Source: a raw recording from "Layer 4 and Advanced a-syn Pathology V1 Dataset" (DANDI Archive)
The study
Alpha-synuclein preformed fibrils, which seed Lewy-like aggregates, were injected into mouse primary visual cortex (V1). Neuronal calcium was then imaged in vivo to follow activity in layer 4 (3-6 months later) and at an advanced stage of pathology (11-13 months, the set this file belongs to).

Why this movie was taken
It records spontaneous activity 11 months after injection in live Thy1-jRGECO1a mouse 1258; the file does not say whether it got fibrils or was a control. Two-photon imaging of jRGECO1a, a red calcium indicator in excitatory neurons, brighter when they fire; it does not label aggregates. Left: fluorescence, fixed contrast. Right: same field, rise above each pixel's 30th percentile in this clip (dF/F), black 0% to white +62%; fine speckle is noise, embossed edges are tissue motion. Raw rate 10 Hz; 4 raw frames averaged per movie frame, about 0.4 s apart, 0 to 59.6 s, an excerpt (raw frames 1665-2264 of 3000). Frames were rigidly aligned and smoothed in time and space, so brief events are blurred. No bleaching correction is stated. Scale not recorded; the picture may be rotated or mirrored.

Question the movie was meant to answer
Which cells, if any, change in brightness during the spontaneous run, when, how often, and separately or together?

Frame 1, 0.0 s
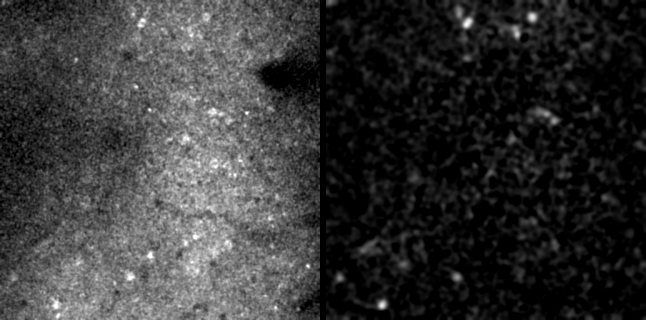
This is a patch of primary visual cortex in a living mouse, where excitatory neurons carry jRGECO1a amid a dense felt of dendrites and axons. When such a neuron fires, voltage-gated channels admit calcium, the sensor binds it and brightens, and the signal outlasts the spikes by hundreds of milliseconds as calcium is pumped out. With no stimulus programmed, the activity should come from ongoing cortical and thalamic input, shaped by local inhibition and arousal. The experiment asks whether advanced alpha-synuclein pathology alters that activity, but this animal's treatment is unknown and aggregates are unlabelled.

The labelled neuropil gives a diffuse glow, dotted with small bright bodies. Some are probably somata or neurites cut in cross-section; the tiniest could be sensor trapped in lysosomes, which is known to accumulate in Thy1-jRGECO1a mice (PMC6181368), or autofluorescent lipofuscin in an animal this old. A sharply dark wedge is probably a blood vessel or its shadow.

Activity is sparse at the start. A loose group of compact spots along one edge, and a few near the opposite edge, stand above their own baselines, as does a fainter elongated patch between them, consistent with a few neurons carrying raised calcium from recent firing. Most of the tissue, including nearly all of the enlarged region, stays at noise level. One frame cannot show whether these cells fired together.

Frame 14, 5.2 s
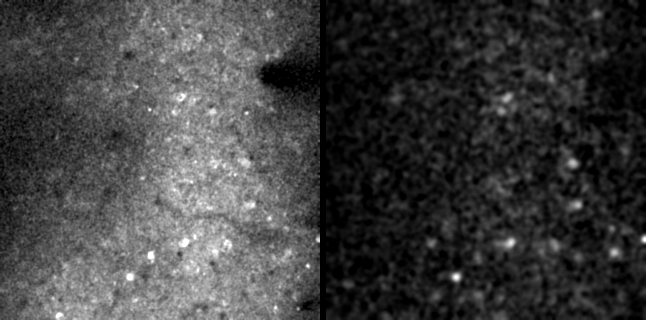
Activity passes among different neurons, then several are active together. The group raised at the start has mostly faded by 0.8 s, as expected if those cells stopped firing and cleared their calcium. A few scattered cells then brighten in turn. One rises faintly at 3.6 s, peaks at 4.4 s and is waning at 5.2 s, a transient of a second or two that probably reflects a short burst of spikes. At least two cells fire repeatedly: one is raised at 1.6 s and again at 5.2 s, another at 2.4 and 5.2 s, each dimming in between.

By 5.2 s about half a dozen cells are raised at once over a weak, widespread rise in the neuropil. This could reflect shared synaptic input or an arousal shift, though a small focus shift could also lift the background. Some active bodies are rings with dark centres, supporting somata whose nuclei exclude the sensor.

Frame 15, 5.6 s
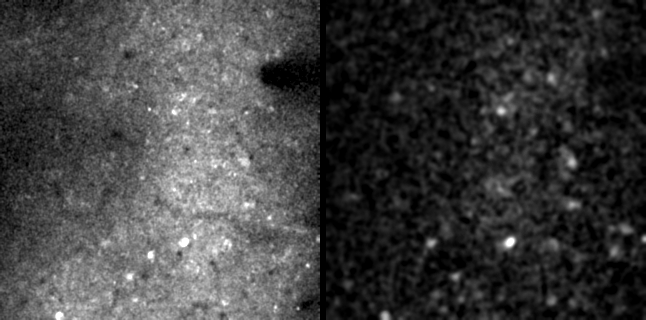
The neurons that were active together now diverge, so they shared a period of raised activity but did not follow one common time course. One soma already raised at 5.2 s climbs further to become the strongest signal in the field, reaching the top of the dF/F scale. It probably kept firing, adding calcium faster than its pumps and buffers could remove it. Several partners dim over the same 0.4 s, one of them sharply, as expected if their bursts had ended and calcium was being cleared.

Other cells join: a soma well to one side of the brightest one and a cell at the field's lower edge rise, while in a close pair one member gains as the other fades. The opposite changes argue against a uniform brightness artefact, though a slight tissue shift, hinted at by faint embossed edges, could contribute to the smaller ones. Staggered recruitment under a shared drive is plausible, but temporal smoothing prevents precise ordering of spike onsets.

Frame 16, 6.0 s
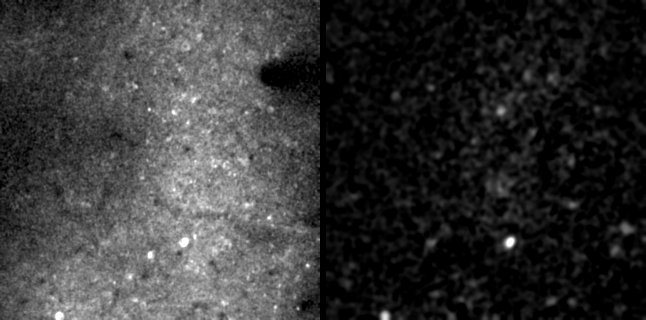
The shared episode of activity is ending: most of the neurons that were raised lose signal together within 0.4 s, and the weak neuropil rise falls with them, from about 7% above baseline to 2%. The elongated soma loses most of its signal, and so do the cell well to one side of the brightest soma and a cell at the right edge. Two others dim but stay visible, probably still clearing calcium after firing slowed.

A parallel fall in somata and neuropil fits withdrawal of common synaptic input. The fine structure of the plane looks unchanged across the fall, so a focus shift is an unlikely cause. Certain cells are also spared: the brightest soma stays at the top of the scale, and the lower-edge neuron that had just joined climbs further. These two probably kept firing; clipping hides whether the brightest is still climbing or already declining.

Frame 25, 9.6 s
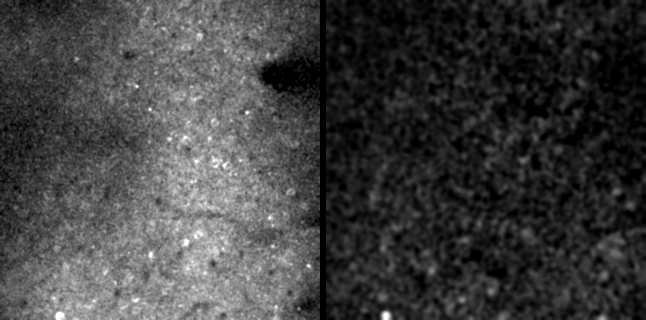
The shared episode gives way to a deep field-wide low, then the neuropil recovers fully while very few somata fire. The brightest soma is losing signal by 6.4 s and is at baseline by 7.2 s, as expected if it stopped firing and cleared its calcium. At 7.2 s nearly all the tissue lies below its own baseline, by about 12% on average. Most of the tiny steady bright bodies hold their brightness through this dip, so a change of laser power or of absorption by blood is unlikely to explain it; a real loss of calcium signal in the neuropil, as synaptic input was withdrawn, fits better.

At 8.0 s three separate cells, including the formerly brightest, rise while the background is still low, which favours real transients; they fade within about a second. The neuron at the field's lower edge, lost at 7.2 s, recovers strongly by 8.8 s and stays high at 9.6 s, probably through renewed firing. By 9.6 s the neuropil is back about 7% above baseline, as high as in the episode at 5.6 s, yet the lower-edge neuron is almost the only soma raised. Neuropil input and local somatic firing can therefore separate; the axons and dendrites in the neuropil include those of cells outside the plane.

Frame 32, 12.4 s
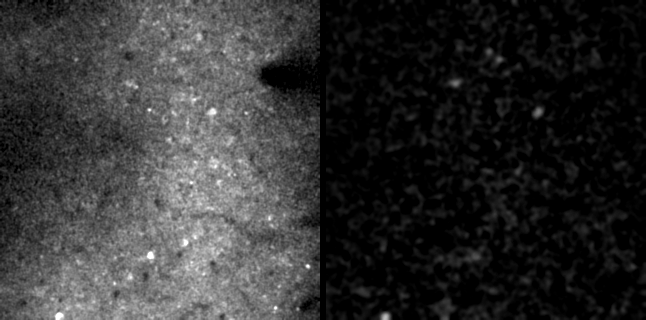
Firing passes from cell to cell rather than recruiting the group again. The neuron at the lower edge stays strongly raised until 12.0 s and only begins to wane at 12.4 s, so several seconds of elevated calcium probably reflect repeated spiking, longer than one sensor decay. Beside it in time, a neuron toward the right edge, already rising at 9.6 s, peaks at 10.4 s and has lost more than half its signal by 11.2 s, as a brief burst would look. A different pair near the lower left is raised around 11.6 s and fades by 12.4 s, while a soma below and left of the vessel brightens from 11.6 s onward.

The neuropil sinks steadily again, which could mean weakening shared input. By 12.4 s, however, fine bodies and a thin dark vessel-like line look different, suggesting a focus shift. The few spots newly raised near the top at 12.4 s may therefore be cells entering the plane, and the late soma needs the same caution.

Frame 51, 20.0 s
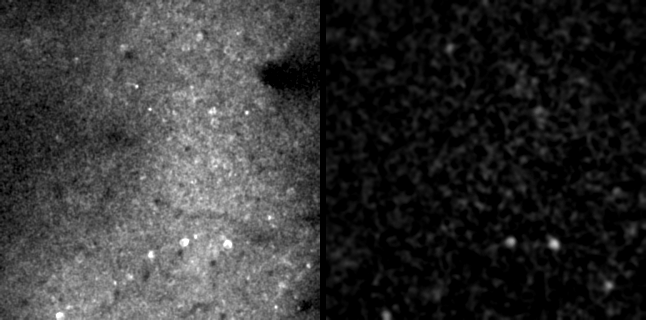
The network goes through another brief period of wider activity, then a field-wide low, and then individual neurons become active again. At 13.6 s several scattered cells rise over slightly brighter neuropil, as shared input could produce. They are not locked together: the strongest, toward the right, is already fading at 14.0 s, and by 14.4 s a different soma lower in the field has reached the top of the scale, where it stays until 15.2 s, probably after a strong burst.

By 16.0 s that soma is near baseline and almost the whole field is dim, most deeply on the right. Loss of input could contribute, but the uneven dip could also reflect a blood-volume change.

The neuropil recovers by 17.6 s. From 18.4 s the soma below and left of the vessel brightens again beside a close neighbour, and the lower-edge neuron is active again. The first soma's return makes its earlier rise more likely to be real firing. By 20.0 s that pair is fading, while the soma that peaked at 14.4 s is raised again, more weakly, alongside another cell.

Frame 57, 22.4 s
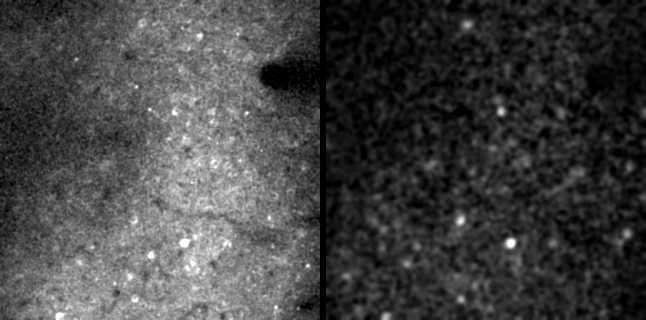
The network moves from isolated firing, through a quiet spell, into another broad rise in activity. The two neighbouring somata raised at 20.0 s separate: one loses its signal by 20.8 s, while its partner climbs, peaks around 20.4-20.8 s and declines over the next second or more, probably after a longer burst. The neuropil is lowest around 21.2 s, so this partner keeps its calcium high with little sign of shared drive.

The first soma begins to brighten again at 21.6 s, before the general rise is clear, and reaches the top of the scale by 22.4 s as its partner sinks toward baseline. These neighbours evidently can fire independently. From 22.0 s the neuropil brightens, to about 9% above baseline by 22.4 s, and several scattered somata join, as renewed common synaptic input could produce. The fine structure of the plane stays essentially the same through the rise, so most of these recruits probably fired rather than entered the plane.

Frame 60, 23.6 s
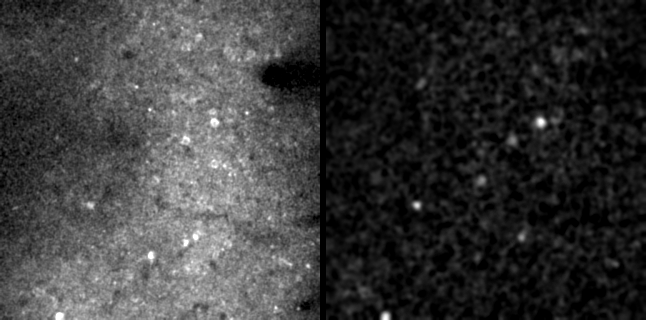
The raised activity moves to a different set of neurons as the shared rise in the neuropil subsides. The soma at the top of the scale holds there through 22.8 s, then falls steeply and is close to baseline by 23.6 s, as expected if its burst ended and its calcium was cleared. Several cells raised with it at 22.4 s also fade.

Meanwhile a ring-shaped soma below and left of the vessel rises from 22.8 s and stays strong from 23.2 s, while two weaker cells nearby peak around 23.2 s and then wane. The lower-edge neuron climbs again and stays high, and a cell toward the left, weak at 23.2 s, brightens sharply by 23.6 s. Its rise against a falling background favours firing of its own over a field-wide drive.

The fine structure of the plane changes little over this second, so the turnover is probably real firing; even so, the apparent handover need not mean one group excited the next.

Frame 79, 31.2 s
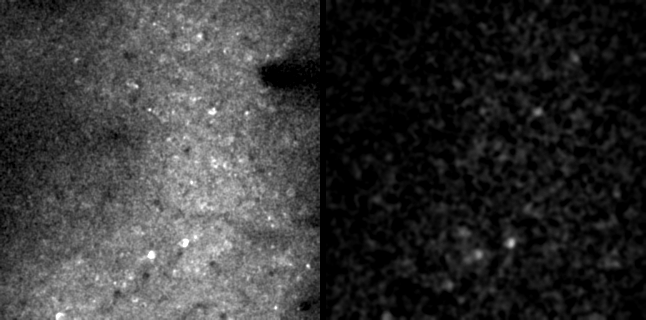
The network settles into sparse firing with one small rise, then another broad rise in the neuropil recruits few somata. The strong soma below and left of the vessel and the cell toward the left both lose most of their signal by 24.8 s, as calcium clearance after a burst would produce. Around 25.6 s the neuropil lifts by about 4% and several cells join weakly, including that same soma. The lower-edge neuron remains bright throughout, dims by 26.0 s, and is at the top of the scale at 30.0 s before fading by 31.2 s, so its repeated firing continues.

Around 27.2 s almost no soma stands out. The neuropil brightens from 28.8 s, to about 6% above baseline by 29.2 s, when the right-hand neighbour of the lower soma is raised without it. By 30.0 s a few weak cells beyond the vessel join, as common synaptic input could produce, though part of the background change could be blood volume.

By 31.2 s this group has faded and a lower soma is the strongest. Its close neighbour was raised instead at 23.6 and 26.0 s, suggesting that they fire separately. The weak spot below and left of the vessel is beside the earlier strong soma, probably a different cell.

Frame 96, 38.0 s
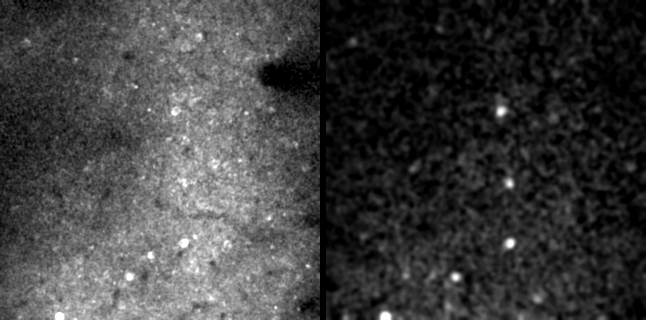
The network alternates between local bursts and near-silence, then enters another shared rise. At 32.4 s the lower soma from 31.2 s is at the top of the scale, and a strongly raised soma just below it is flanked by two weaker cells, so close neighbours here can be active together. The lower soma is back to baseline by 33.6 s while the one below still wanes; it rises again, modestly, at 34.4 s without that partner.

By 35.6 s the neuropil is near baseline and one soma just left of the vessel is strongly active almost alone, probably driven by its own inputs rather than a field-wide one. It is quiet by 36.8 s, when the lower-edge neuron resumes and the soma below the lower one fires again.

By 38.0 s the neuropil has brightened, most in the lower half of the field. The lower soma and a cell to its left, raised together at 34.4 s and earlier around 5 and 8 s, are again strong together, hinting at shared input. A ring-shaped soma below and left of the vessel also joins, with another beneath it. It is not the cell active at 23.6 s, which stays quiet, so different neurons in that neighbourhood take part in different episodes.

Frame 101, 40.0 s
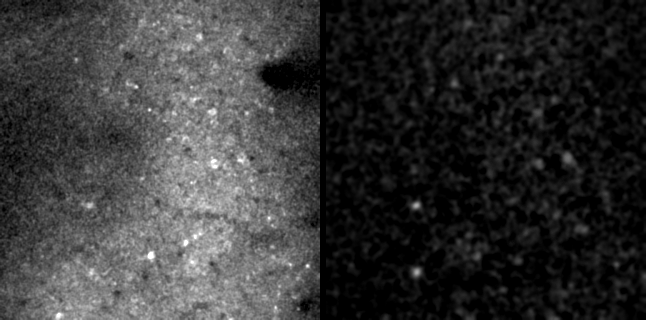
The shared rise breaks up and firing passes to a different set of neurons. The ring-shaped soma below and left of the vessel, the soma beneath it and the cell left of the lower soma have lost about half or more of their signal by 38.8 s, as the neuropil falls too. This fits withdrawal of common input followed by calcium clearance. The lower soma holds through 38.4 s before dropping, while a neighbour to its right appears at 38.4 s and is still strong at 38.8 s, so the group ends staggered. The lower-edge neuron lasts through 38.8 s and has lost half its signal by 39.2 s.

Two well-separated cells toward the left then rise together from 39.2 s, peak around 39.6 s and wane by 40.0 s. Their matched rise while the neuropil is flat suggests selective shared input rather than field-wide drive, though one coincidence could be chance. A weaker pair below the vessel also brightens around 39.6 s. By 40.0 s the neuropil has eased but still sits about 3% above baseline, so the network is winding down rather than silent.

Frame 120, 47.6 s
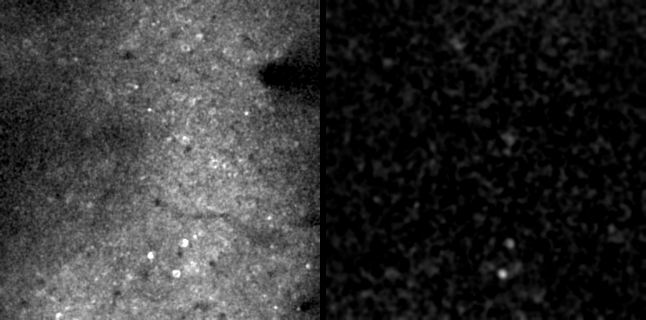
The network stays mildly raised for several seconds, then falls to a low while a few neurons fire strongly. By 40.8 s scattered somata toward the vessel are raised over brighter neuropil, as common input could produce, while the two coactive cells on the left are fading. By 42.4 s activity includes a close pair low in the field.

A soma just above that pair fires in separate bouts rather than steadily: it nears the top of the scale at 44.0 s, peaks again at 45.6 s, is close to baseline at 46.8 s and rises weakly at 47.6 s. The pair's left member, at baseline at 44.8 s, stays at the top of the scale from 46.0 to 47.2 s, with its partner reaching only about half that, then wanes to a dim-centred ring, as expected if its burst ended. Meanwhile the neuropil drops from about 5% above baseline at 45.6 s to about 2% below at 46.8 s, so this cell's firing outlasts the widespread drive.

One left cell also returns at 46.4 s without its partner from 39.6 s, weakening the earlier suggestion that those two consistently share input.

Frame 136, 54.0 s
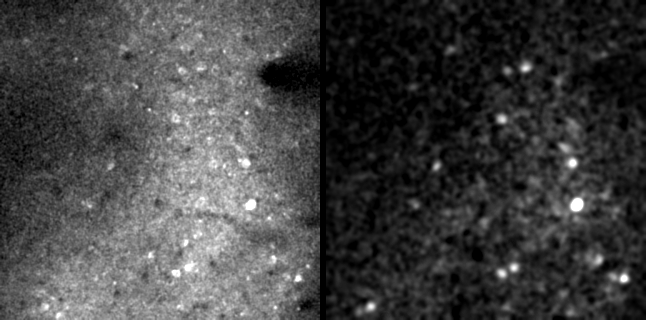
The network passes from small bursts through a lull into its broadest shared episode so far. The soma above the close pair and the pair's left member lose their signal by 48.8 s, then rise together at 50.8 s with a third cell to their left, so these neighbours probably share some input. The lower-edge neuron fires strongly at 49.2-49.6 and again at 50.8 s. By 51.6 s the neuropil is about 4% below baseline and nearly all somata are low or fading, though blood volume could deepen that dip.

By 54.0 s the neuropil is about 9% above baseline, most strongly in the quarter around the leading soma, and about a dozen scattered somata are raised, as strong common synaptic drive could produce. That soma, on the right, unremarkable at 52.8 s, is at the top of the scale from 53.6 s, and the one above it reaches that level by 54.0 s, probably after intense bursts. Both pair members are active, but the soma above them and the lower-edge neuron are not, while a neighbour of the latter is. Recruitment therefore remains selective. A slight focus change could add some of the weaker recruits.

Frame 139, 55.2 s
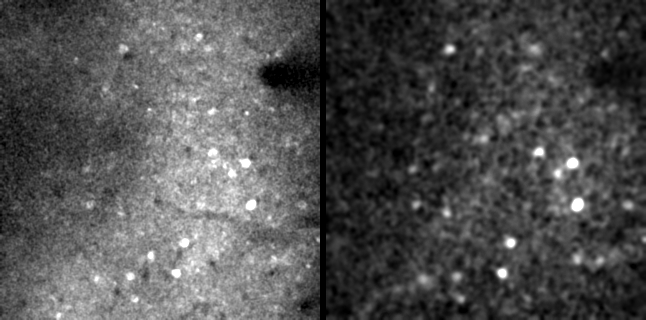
The shared episode continues to build, with its membership turning over within about a second while the neuropil climbs from about 9% to 15% above baseline. Sustained common input could hold the network in this state, with each neuron's own inputs, local inhibition and adaptation setting when it fires. The strongest soma on the right and the one above it both stay at the top of the scale, probably through continued firing. Between them and to the left, one neighbour appears at 54.4 s and is strong by 54.8 s, and another joins only at 55.2 s.

Meanwhile several early members, including two in the upper field and one at the right edge, fade as calcium clears. In the close pair, the right member drops by 54.4 s while the left strengthens and the soma above them rises, so that soma was recruited late rather than left out.

The vessel-like line and fine cell rings also change slightly, so a focus shift may explain some weak arrivals and losses.

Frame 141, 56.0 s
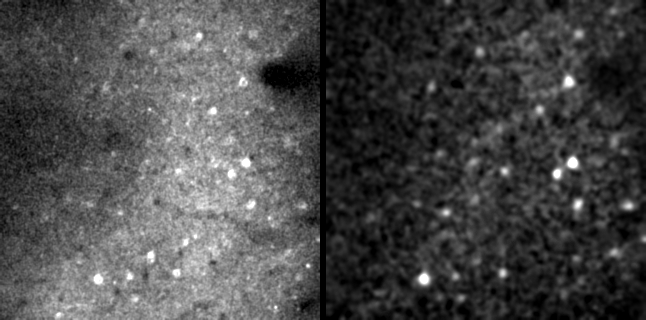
The shared episode peaks at 55.6 s, with the neuropil about 16% above baseline and nearly twenty somata raised, and begins to wind down unevenly by 56.0 s. An upper-left soma, one left of the right-hand cluster and the late-recruited soma above the close pair lose about a third to a half of their signal by 55.6 s and most of it by 56.0 s. That speed fits ordinary calcium clearance once firing stops, since the sensor's half-decay in visual cortex of Thy1-jRGECO1a mice is about 0.11-0.18 s (PMC6181368). The long-leading soma on the right wanes later, as does the pair's left member, which fits slowing spikes and calcium removal.

The soma above that leader stays at the top of the scale, and its neighbour strengthens, so both probably keep firing. A lower-left neuron, already rising at 55.2 s, is at the top of the scale by 55.6 s. It is not the recurrent lower-edge neuron, which stays near baseline. It holds its peak as the neuropil falls, which favours its own burst.

A ring-shaped soma beside the vessel, barely above the neuropil at 55.6 s, is strong at 56.0 s; firing or entry into the plane could explain it, as the vessel-like line also blurs.

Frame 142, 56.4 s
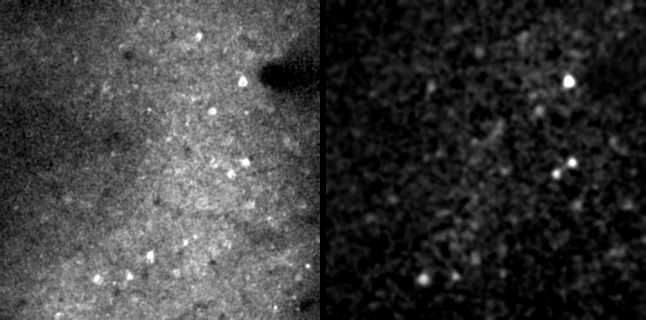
The shared episode collapses, leaving a few neurons active as the neuropil drops from about 12% to 5% above baseline within 0.4 s. The soma beside the vessel, already strong at 56.0 s, holds at the top of the scale against this falling background. That favours a burst of its own over simple entry into the plane, though a focus shift could still add to it.

The long-leading soma on the right loses more than half its signal, and several weaker cells through the middle and upper field nearly vanish, as expected if shared input was withdrawn and calcium was cleared. The vessel-like line is also blurring, so some of these losses may involve focus. The two neighbouring somata above the former leader decline but remain strong, probably clearing larger calcium loads or firing more slowly.

The lower-left neuron already drops from its peak, so its burst was probably brief, while the weaker cell to its right holds its signal. Even nearby neurons therefore leave the episode at different times.

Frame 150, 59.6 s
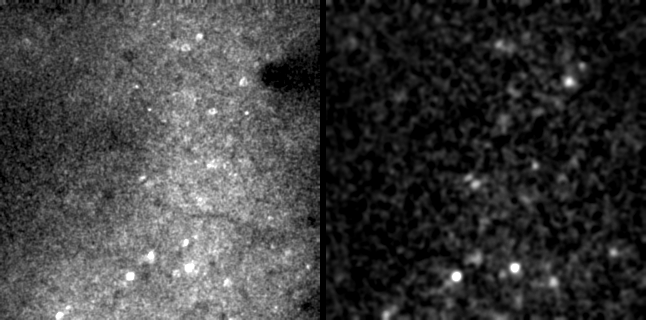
The network falls quiet after the shared episode, then another broad rise begins as the clip ends. The soma beside the vessel stays at the top of the scale through 57.2 s and fades by 58.0 s; the two neighbouring somata on the right fade sooner, as expected when bursts end and calcium is cleared. Within the lull, an upper soma, a cell below and left of the vessel and one near the right edge are raised together around 58.0-58.8 s. The vessel-like line is at its most blurred from about 56.8 to 58.8 s, so the plane had shifted and some of these may be cells brought into view.

Low in the field, one member of a close pair is active at 57.6-58.0 s. The other is strong by 59.2 s and tops the scale at 59.6 s while the first is much weaker, so these neighbours again fire separately. The cell right of the former lower-left leader, moderately raised until 57.6 s and at baseline at 58.4 s, surges to the top of the scale by 59.2 s without that leader. The lower-edge neuron also resumes at 59.2 s.

The neuropil brightens at 59.2 s and the vessel-side soma returns by 59.6 s, consistent with renewed common input, though the line sharpens again and returning focus probably contributes. Across the clip, neurons fire repeatedly in shifting combinations; without treatment identity, this cannot be attributed to pathology.

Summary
In this visual cortex, excitatory neurons fire from ongoing synaptic input, and jRGECO1a brightens as calcium enters and fades as it is cleared. Activity alternated between sparse firing of single cells and broad rises of the neuropil, the largest near 5.6, 9.6, 22.4, 29.2, 38.0, 44.4 and 55.6 s, with another starting at 59.2 s. Common synaptic drive modulated by arousal could produce these rises, while each cell's own inputs, local inhibition and adaptation probably set who fired and when. Soma recruitment varied: nearly twenty somata were raised at 55.6 s, no more than about eight in any earlier rise, and almost only the lower-edge neuron at 9.6 s.

Membership turned over within about a second: in the 54-56.4 s episode, some somata faded while others started late. The neuropil fell below baseline near 7.2 s (by about 12%), 16, 26.8, 34, 46.8 and 51.6 s. Some neurons fired without a field-wide rise, such as one left of the vessel at 35.6 s, so shared drive was not required. A blurred vessel-like line shows focus shifts at about 1-4 and 56-59 s; elsewhere the plane looks steady. Blood volume may contribute, but in other recordings from mouse visual cortex it changed a calcium-independent label by only about 1% at running onset (PMC12119086), against swings here of -12 to +16%.

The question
The movie answers this partly. About fifty to seventy soma-sized spots brighten clearly at least once, about two dozen of them strongly, usually for about a second. The most frequent is the lower soma, just above the close pair, with about eleven rises; it reaches or nears the scale top at 5.6, 22.4, 32.0, 38.0, 44.0 and 54.8 s. The lower-edge neuron has the longest bouts (about 5.6-6.4, 8.4-12.4, 18.4-25.6, 29.6-30.8, 36.4-39.2, 48.8-51.2 and from 59.2 s) and largely sits out the 54-56 s episode. Cells fire both separately (9.6 s; 35.6 s) and in loose, staggered groups (54-56 s); usually two or three are raised at once. Exact counts, event rates and synchrony remain uncertain because smoothing blurs onsets and the late focus shift mimics weak recruits. One minute from an animal of unknown treatment shows nothing about pathology.

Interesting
1. The neuropil and the somata in the plane can separate. The neuropil rose equally, by about 7%, at 5.6 and 9.6 s, but six to eight somata were raised in the first and one in the second. The rises came at irregular intervals with no steady rhythm, and swings of similar size appear in another spontaneous run of this mouse. I am fairly confident of the difference; that the second rise came from axons and dendrites of cells outside the plane is a guess. Imaging several depths alongside pupil, running and a calcium-independent marker would test it.

2. Close neighbours changed their relationship. The low pair was active together at 54.0 s, but its right member was much stronger at 59.6 s. The lower soma showed no correlation with the soma to its right, yet a weak one with a cell farther away on its left. They may share some input while keeping private drive or inhibition. I am fairly confident of the separate firing, less so of the cause. Unsmoothed correlations, followed by paired recordings or holographic stimulation, would test this.

3. Most of the tiny steady bodies kept their brightness at 7.2 s while the neuropil around them lost over a tenth of its signal. That makes the dip more likely a real fall in neuropil calcium than a change in illumination or absorption. The bodies could be jRGECO1a trapped in lysosomes, known in these mouse lines (PMC6181368), lipofuscin, or inactive labelled structures; confidence is moderate that they are inactive, low on identity. Spectral imaging and postmortem staining, including phosphorylated alpha-synuclein, could identify them.

